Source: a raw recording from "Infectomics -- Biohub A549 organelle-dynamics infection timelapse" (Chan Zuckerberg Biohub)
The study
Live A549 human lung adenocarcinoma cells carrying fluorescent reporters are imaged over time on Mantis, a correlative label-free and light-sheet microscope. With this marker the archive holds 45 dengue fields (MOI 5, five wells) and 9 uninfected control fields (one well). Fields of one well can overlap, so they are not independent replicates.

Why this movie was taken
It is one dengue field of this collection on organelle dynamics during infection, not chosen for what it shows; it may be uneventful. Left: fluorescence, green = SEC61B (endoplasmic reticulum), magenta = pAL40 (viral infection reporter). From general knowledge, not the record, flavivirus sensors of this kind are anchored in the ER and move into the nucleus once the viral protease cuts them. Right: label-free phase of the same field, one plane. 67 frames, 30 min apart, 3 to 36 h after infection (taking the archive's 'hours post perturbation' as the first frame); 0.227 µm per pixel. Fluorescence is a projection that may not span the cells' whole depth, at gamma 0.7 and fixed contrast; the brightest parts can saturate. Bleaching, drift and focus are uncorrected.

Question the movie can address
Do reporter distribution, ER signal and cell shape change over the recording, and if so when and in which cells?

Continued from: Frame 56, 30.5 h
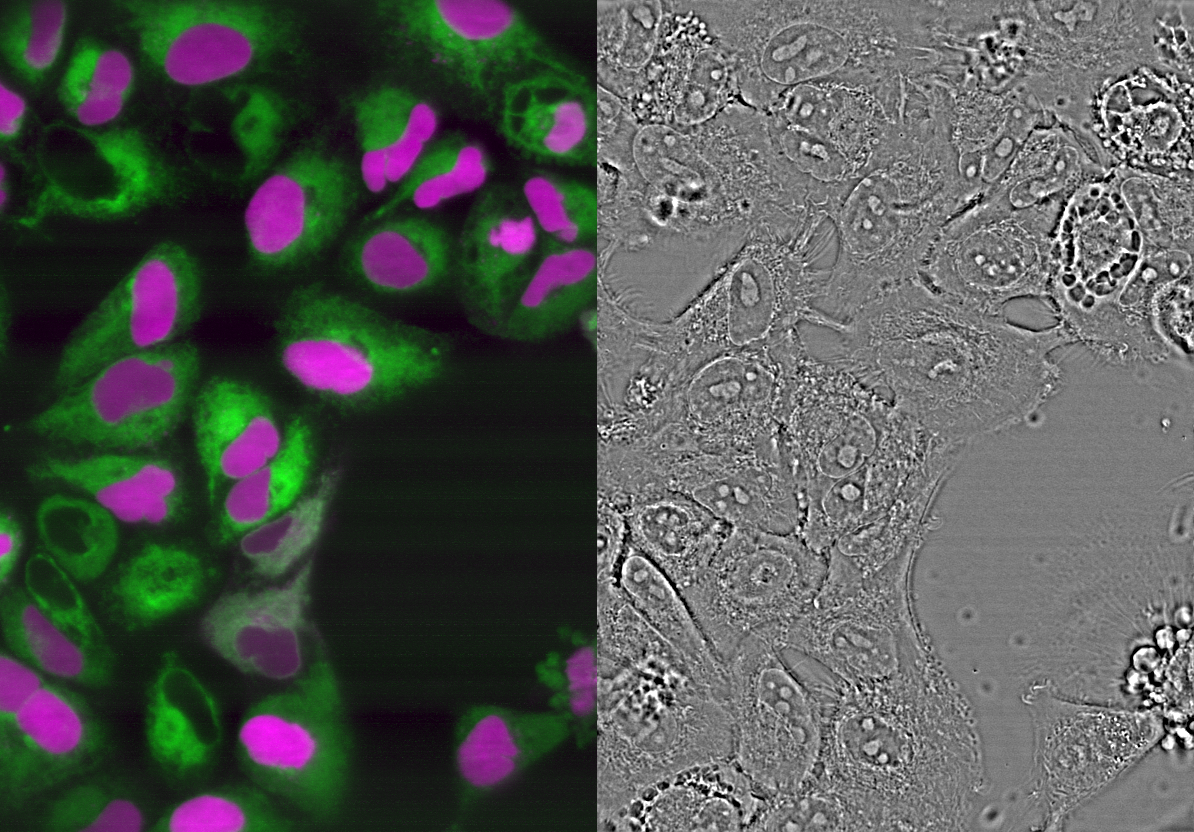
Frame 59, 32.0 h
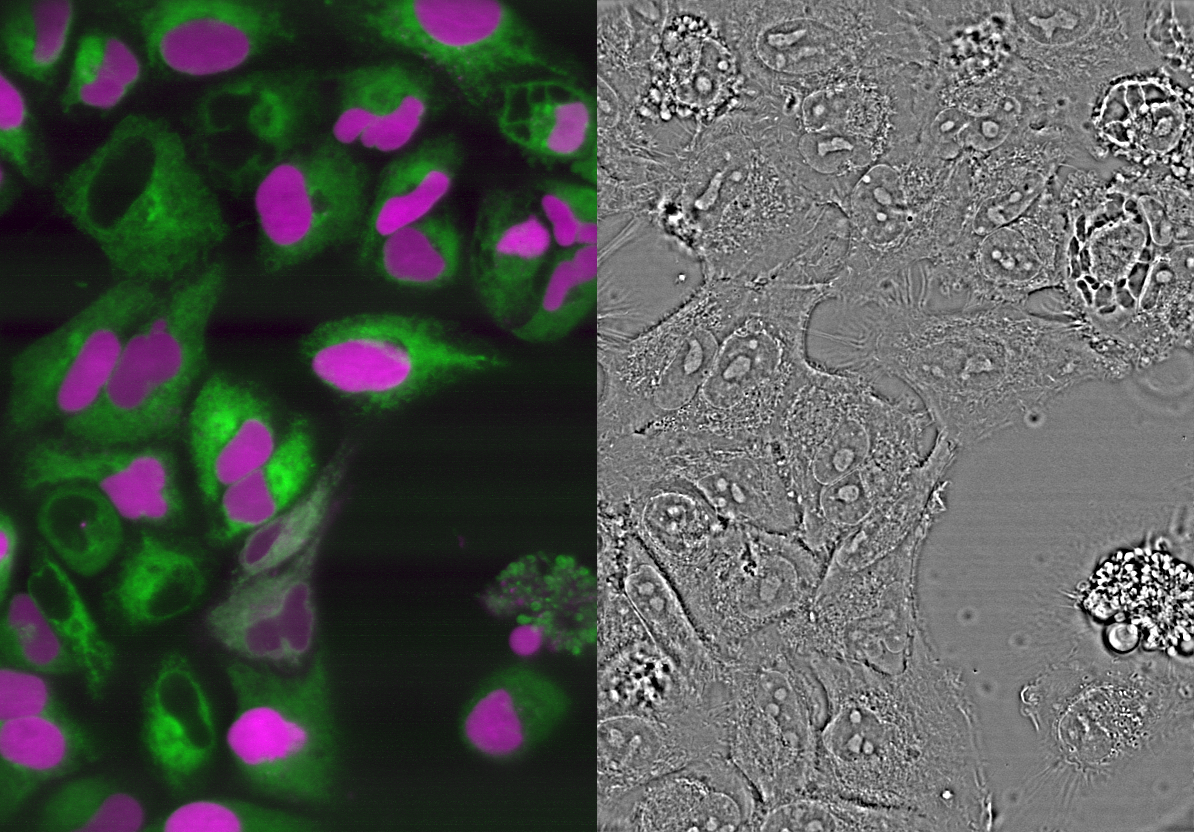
Vacuolation is a slower route of damage than the abrupt blebbing, and the vacuoles can recede. In the right-edge vacuolated cell, the round vacuoles become larger, angular compartments, as if fusing or pressing together, while its crumpled nucleus holds at about 52 to 60 µm² and keeps pAL40. Nuclear shrinkage therefore did not mean imminent lysis here. The bottom-edge cell's ring of vacuoles, prominent at 31.0 h, is largely gone by 32.0 h. The upper-left protease-positive cell with beaded margins stays a vesicle-rich body, its reporter-filled nucleus now folded.

The blebbed lower-right cell is fragmenting: by 31.0 h its SEC61B lies in many small bodies, and by 31.5 h pAL40 fills a separate smooth sphere, probably an apoptotic body or nuclear remnant still bounded by membrane. Its neighbour survives but loses its tapered extension and rounds in outline.

The reporter-poor upper-left cell spreads into the adjacent gap, its dense juxtanuclear ER thinning into a broad reticulum by 32.0 h, so this redistribution probably accompanies spreading. The island-margin nuclei stay dim, although the lower one becomes deeply notched, so lobing does not require strong reporter cleavage.

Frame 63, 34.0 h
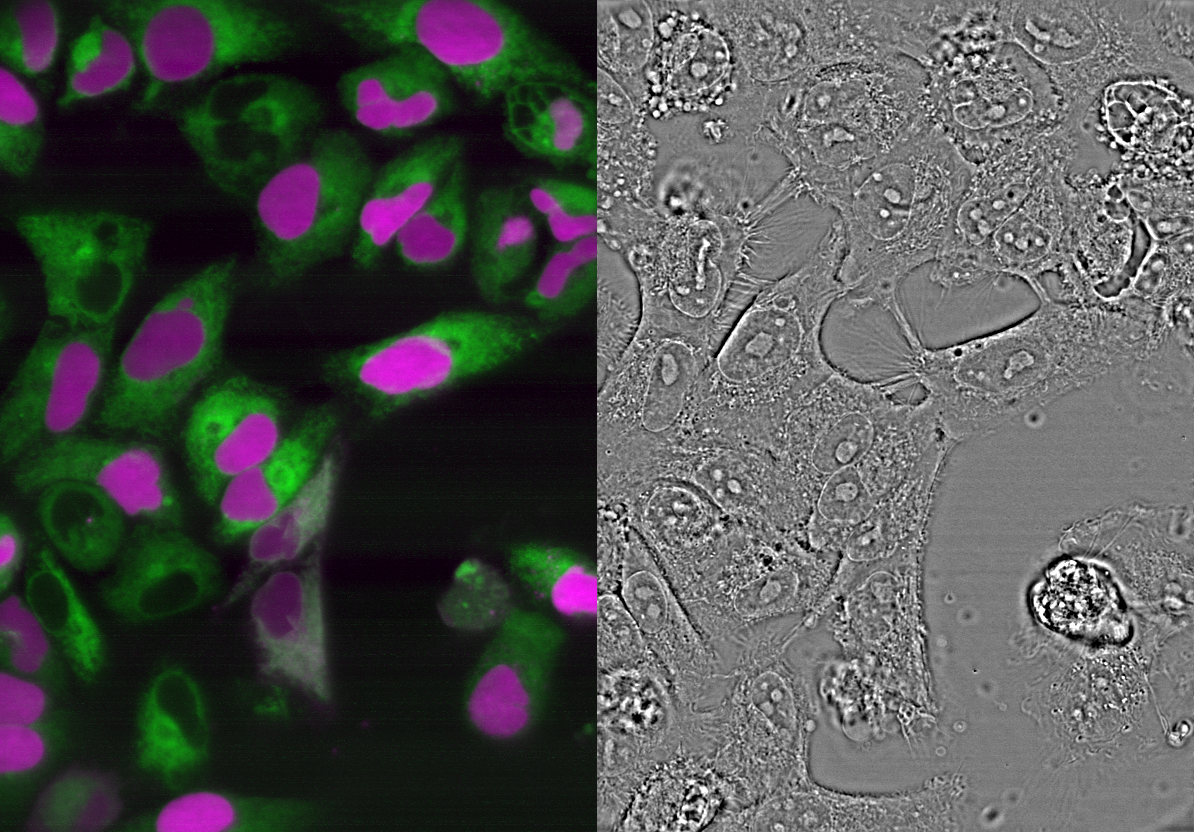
Another protease-positive cell probably dies abruptly, at the island's lower margin. It is flat with bright nuclear pAL40 at 32.5 h; by 33.0 h it is a blebbed body with that nuclear signal gone, only weak, diffuse reporter shows at 33.5 h, and by 34.0 h SEC61B traces remain beside a fading phase remnant. Loss of membrane integrity could release the reporter, though the body may also have left the fluorescence projection. The earlier lower-right corpse consolidates into a smaller, dimmer body, and its reporter-filled sphere is gone by 34.0 h.

In the right-edge vacuolated cell, the compartments give way to a crescent gap as its nucleus shrinks further, from about 53 to 33 µm² between 32.5 and 34 h, so this cell is probably failing. The bottom-edge cell, rounded after losing its vacuoles, has nuclear pAL40 that becomes faint and diffuse by 33.0 h, probably leakage, though mitosis is not excluded. The bilobed-nucleus cell near the top gains a beaded rim but keeps reticular ER.

Survivors rearrange: the lower island-margin daughter extends toward the vacated space, its nuclear pAL40 still modest, while the reporter-poor upper-left cell retracts, leaving fibres across a widening gap.

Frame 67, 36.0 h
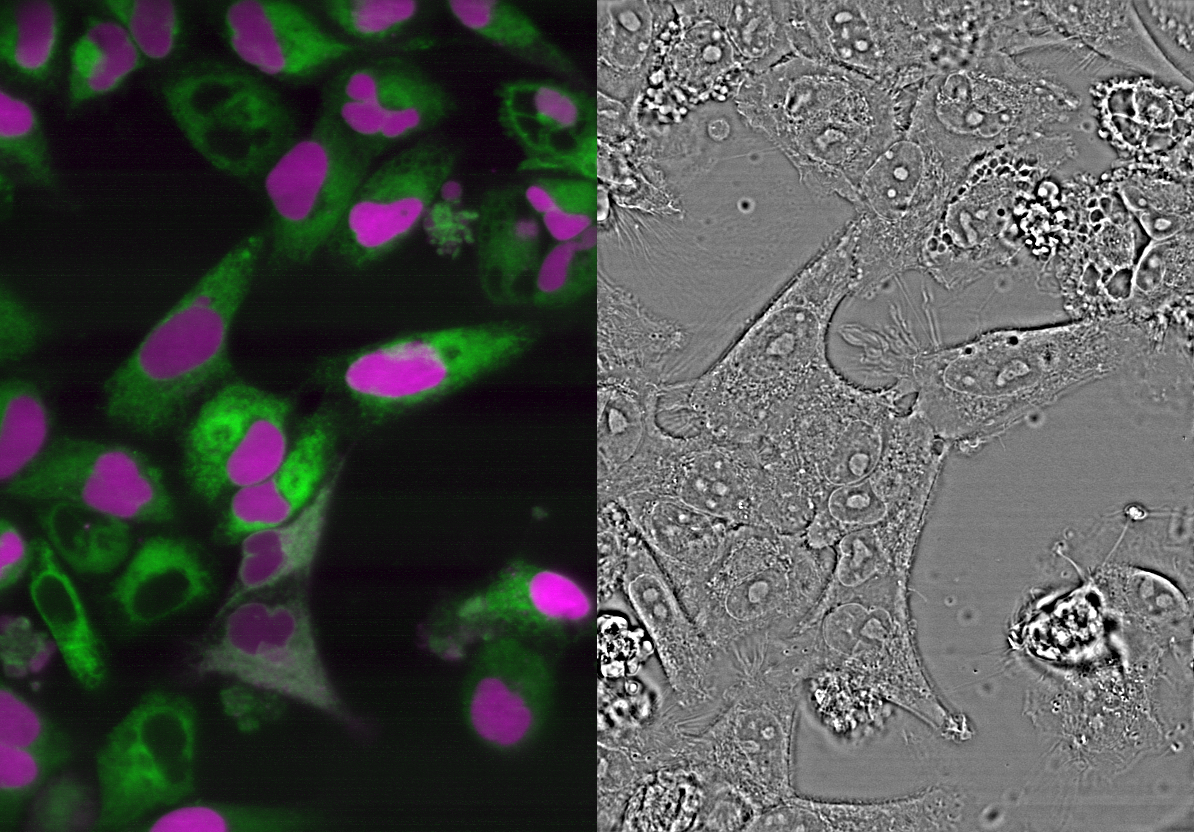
Mitosis and apoptosis still proceed together at the end of the recording. Along the top edge, one protease-positive cell disperses its nuclear pAL40 at 34.5 h and is two cells with reporter-filled nuclei by 35.5 h. A larger neighbour disperses its own at 35.0 h and probably has two daughters by 36.0 h.

In the paired cells at the upper right, one is intact at 35.0 h but blebbed by 35.5 h, its pAL40 split among small round bodies, as expected of apoptotic nuclear fragmentation. A left-edge cell also breaks up by 35.0 h. The dead cell's neighbour is ringed with vacuoles by 36.0 h. The old right-edge vacuolated cell refills with vacuoles while its shrunken nucleus loses more than half its pAL40 from 34.5 h, more than the field as a whole dims, so its nucleus is probably failing. The bilobed cell near the top loses most of its beaded rim although its nucleus gains a lobe, so vesiculation can recede.

The reporter-poor upper-left cell retracts out of view, widening the gap. The island-margin nuclei lobe further, their pAL40 still modest. Surviving cells keep reticular ER, so damage remains cell by cell. Uninfected fields hold few such blebbed or vacuolated bodies by now, so a link to dengue is likely, though that comparison rests on one control well.

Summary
SEC61B marks the ER, where dengue translates and replicates. pAL40 probably starts on that membrane and enters the nucleus once viral protease cuts it free. The typical nucleus holds about 0.55 of the cytoplasmic pAL40 level at 3 h, 1.1 at 9.5 h, 2.2 at 11.5 h and more than 3 by 12.5 h. The first cells rise between about 5 and 8 h, close to the 8 h reported for a similar reporter [PMC9640912]. The staggered onset suggests differing entry or translation times.

These cells keep dividing. At mitosis pAL40 spreads through the cell as the envelope opens, then refills daughter nuclei within about 30 to 60 min; such divisions continue to about 36 h. SEC61B is partitioned around the chromosome zone and rebuilt around daughter nuclei.

Damage comes later and cell by cell. About eight probable deaths by abrupt blebbing or breakup appear from 23 h, and several cells become vacuolated from about 25.5 h. At 36 h most survivors keep a reticular ER.

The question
The movie answers most of this. Reporter redistribution is clear and infection-linked: nuclei stay at about half the cytoplasmic level through 36 h in three uninfected fields of one well, while two dengue fields from other wells follow the same rise as this one. One island-margin cell lags by about 10 h or more, and reporter-poor cells cannot be scored.

SEC61B shows no shared collapse. Its cytoplasmic signal falls by roughly 40%, within the range of the uninfected fields, so bleaching may explain it and no ER gain is resolved. Clear changes accompany mitosis (5.5, 16, 18 h), late vacuolation (25.5 to 36 h) and death. Subtle remodelling could be missed in a projection.

Shape changes through division and migration throughout, and through probable death from 23 h (25.0, 26.5, 30.5, 33.0, 35.5 h). Strongly blebbed or vacuolated bodies build up late in all three dengue fields but stay rare in the uninfected ones, so dengue is the likely cause; one control well and no independent infection marker leave this unproven.

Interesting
1. One cell cleaves its reporter late and weakly. The island-margin cell keeps its nucleus at the uninfected level until about 21 h, then nuclear pAL40 climbs to match the cytoplasm by 27 h. Its daughters at 28.5 h inherit that level and rise only a little. It may be infected late, restrict infection, carry poorly cleaved reporter or leak a little free reporter. The delay is clear, the cause unknown. Staining NS3 and double-stranded RNA after imaging would separate these.

2. Nuclei become lobed or comb-like, sometimes reversibly, without obvious reporter leakage (22, 28.5, 36 h). Mechanical deformation, mis-segregation or infection could cause this. The shapes are certain, but a dengue link is weak: the weakly cleaving daughters lobe too, and indented nuclei also occur in uninfected fields. Scoring more control fields, labelling lamin and chromosomes, and relaxing actomyosin would test it.

3. Damage seems to take two routes: abrupt blebbing, and slower vacuolation in cells that retain nuclear pAL40 for hours. Vacuoles can recede, as in the upper-left cell (25.5 to 27.5 h) and the bottom-edge cell (30 to 32 h), while one right-edge nucleus shrinks and finally loses its reporter. They may be swollen ER or endosomes. Beaded rims and an occasional vacuolated cell also occur without virus, so these alone do not mark infection. I am moderately confident the routes differ. Luminal ER and endosome markers, a caspase reporter and protease-inhibited wells would test this.

